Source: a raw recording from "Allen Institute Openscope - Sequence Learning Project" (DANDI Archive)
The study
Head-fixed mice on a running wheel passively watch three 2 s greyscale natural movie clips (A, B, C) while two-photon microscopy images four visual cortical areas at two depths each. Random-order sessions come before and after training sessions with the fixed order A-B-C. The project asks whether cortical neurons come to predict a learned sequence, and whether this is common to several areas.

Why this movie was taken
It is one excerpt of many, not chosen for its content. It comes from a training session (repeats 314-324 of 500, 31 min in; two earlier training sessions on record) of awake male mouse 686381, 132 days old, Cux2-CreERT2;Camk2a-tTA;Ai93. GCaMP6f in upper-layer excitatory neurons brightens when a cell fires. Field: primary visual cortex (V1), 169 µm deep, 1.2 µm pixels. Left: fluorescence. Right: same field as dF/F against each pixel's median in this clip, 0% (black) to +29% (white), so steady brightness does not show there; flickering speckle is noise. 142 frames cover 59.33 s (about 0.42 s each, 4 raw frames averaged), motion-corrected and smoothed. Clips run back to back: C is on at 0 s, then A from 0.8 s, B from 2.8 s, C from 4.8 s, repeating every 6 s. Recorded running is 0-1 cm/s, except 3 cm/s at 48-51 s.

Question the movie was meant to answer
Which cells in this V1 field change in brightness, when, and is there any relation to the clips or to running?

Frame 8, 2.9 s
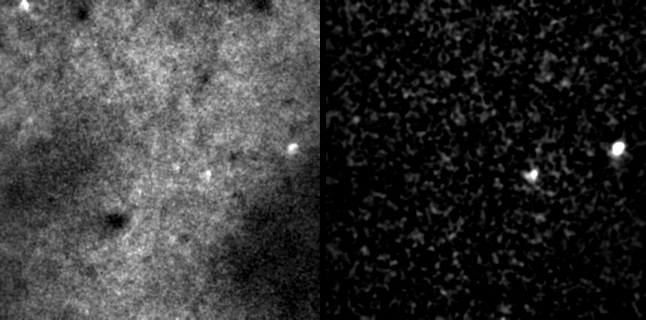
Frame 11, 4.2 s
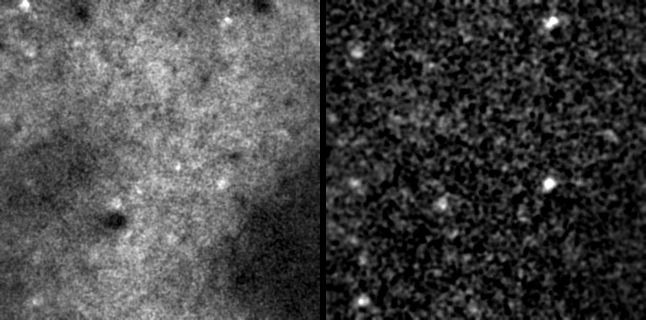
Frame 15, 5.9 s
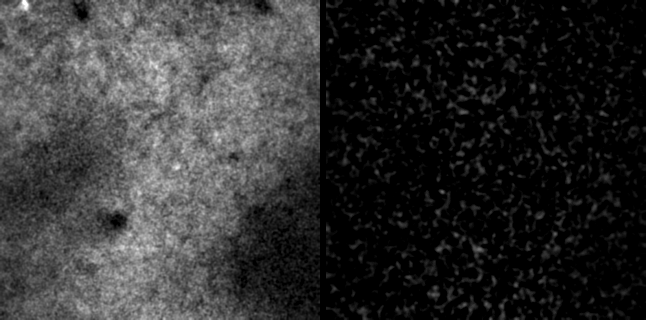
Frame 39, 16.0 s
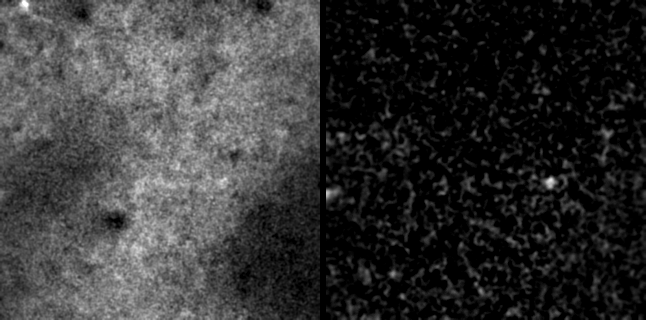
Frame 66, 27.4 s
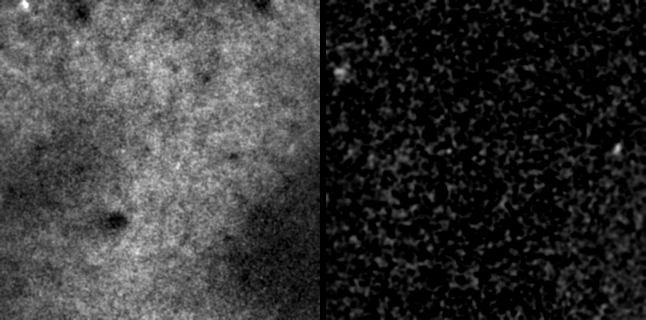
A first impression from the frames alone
A cell that fires at the end of A keeps its timing while its bursts shrink over one minute. Frames: the kymograph shows one burst around the A-to-B change on all ten passes. The first four are the largest and longest. The sixth is a single narrow bar, and later ones recover only partly. Because 6 s is about 14.26 frames, sampling phase slips by about 0.1 s per pass and nearly repeats every four passes, so slow sampling alone should not make passes 1-4 larger than 5-8. The mid-field and low-left somata are strong at 57.2 s, right after a short border-soma burst, so the whole field did not lose responsiveness. Inference: cell-specific adaptation, drifting excitability, or a small local depth change. The burst sometimes starts before B, so it marks late A or anticipates B; the notes' random-order comparison favours A's last images.

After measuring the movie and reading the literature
One V1 cell: steady timing, fluctuating burst size
One visual-cortex cell fired at the same instant near the end of clip A on all ten passes of a one-minute recording while its bursts halved in size after the fourth pass, but the same cell varied just as much in random order five days later, so this looks like ordinary variability in response strength.

What could not be tested comes first: pupil, a depth reference, the 500-repeat raw traces, and this cell before training (in rec_16015026 it lies off the field). The sustained drop did not recur in the one same-mouse movie where the cell was found, and it is not significant once selection is counted.

A soma beside the vessel shadow in V1 fires on 10 of 10 passes near the change from A to B. Burst areas are 0.54, 0.41, 0.56, 0.65, then 0.29, 0.13, 0.25, 0.29, 0.20, 0.20 dF/F x s. The last six average about 0.4 of the first four in every ROI and neuropil setting. This fits a step (SSE 0.050) better than a line (0.125), although the step was placed after seeing the data. Fitted onset stays at 1.80-1.96 s after A onset.

Averaging four raw frames could not produce it: a fixed simulated burst keeps its area within 3%. The dF/F display did not either, since the drop is in the fluorescence panel. Lateral motion and bleaching are ruled out and the footprint is unchanged. A shift of 1-2 µm in depth is not: the nearest neighbour also averages 0.67 on the last six passes, though not significantly and peaking on pass 10. Excerpting matters most: ten passes of 500 can show a chance run.

Five days later, in random order, the same cell responds to 7 of 7 A clips at 1.80-1.94 s, whichever clip follows. It is silent in 20 of 20 other clips, but shows small peaks at 2 of 3 B onsets after grey. So the late part of A is its main drive, not its only one. That session came after training, so a learned cue carried by A is not excluded. Its size there, 1.07, 0.15, 0.88, 0.54, 0.38, 0.50, varies as much as here (coefficient of variation 0.57 against 0.51) without a significant trend.

For this cell alone p is about 0.02. Among 20 reliable cells only this one reaches p<0.05, as chance predicts, and family-wise p is 0.29 for a step and 0.42 for a trend. My earlier 0.08 came from a rounding error. Trends are commoner in two other training movies (6 of 22 and 5 of 17 cells), so slow gain changes do occur; why is untested.

No dataset paper was found. The nearest opened paper, Xia et al. (PMC8397750), reports V1 movie episodes stable in time and unstable in gain. What remains new is one cell's ordering over ten passes. Seen: the drop and the fixed timing. Inferred: ordinary gain variability.

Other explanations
1. Arousal: about 10-15%, untested without pupil. Running is 0-1 cm/s around the step; the rise to 3 cm/s at 48-51 s coincides with a small burst. Cells at (206,175) and (65,273) are also low on passes 5-6 but recover by pass 10; correlation with the target is weak (rho 0.27, 0.33), and across the 12 cells compared rho is -0.24 to 0.36.
2. Cell-specific adaptation: about 8%. For: size falls; 5 of 17 cells fall in the first minute of another mouse's session. Against: some 313 repeats had passed, no gradual decline, and in random order size does not follow the gap since the last A (0.88 after 4 s, 0.15 after 6 s, 0.54 after 20 s).
3. Small depth shift: about 5%. Against: stable map, unchanged footprint. For: the nearest neighbour's ratio is 0.67, though not significant. No z-stack, and the map test was not calibrated for 1-2 µm.
4. Sampling phase, bleaching, neuropil: together under 1%.
5. On timing, separately: learned anticipation of B cued by A. Random order shows that B need not follow, but that session came after training, so a learned cue is not excluded. The pre-training test was not possible. About 8%.

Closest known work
Nearest: PMC8397750 (Xia et al. 2021; opened, passages). Same: mouse V1 L2/3, repeated natural movie, sparse episodes precise in time but unstable in gain; also says responses vary highly from trial to trial within a session. Differs: weeks apart, 30 trials per session, GCaMP6s. Left as new here: only one cell's ten-pass order, which is not significant after selection.
PMC8397766 (Marks and Goard 2021; opened, passages). Same: single movie response events grow or decay. Differs: across sessions.
PMC9481246 (eLife 2022; opened, passages). Same: changing responses to repeated movies, linked to behavioural state. Differs: Neuropixels populations, blocks over an hour apart.
PMC4534383 (Neuron 2015; opened, passages). Same: multiplicative trial-to-trial gain in V1. Differs: gain shared by the population, gratings and plaids.
PMC8674536 (macaque V1 repetition effects; not opened, listing). Different species and stimuli.
Deitch et al. 2021, drift over minutes in Allen movie data: from memory; a search did not return it.

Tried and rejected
Sampling (simulated), neuropil and ROI size, lateral shift, bleaching, footprint change and saturation: none explains the drop. Later onset: first suspected from frame phases, rejected by fitting. Shared late-A gain: correlations weak. Gap since the last A: does not predict size. Corrected during checking: the family-wise step value (0.08 to 0.29; rec_16015704 now 0.043 for step and below 0.001 for trend, so the test can detect trends), the variation comparison (now same ROI), and the claim of no B response (2 of 3 B after grey give small peaks).

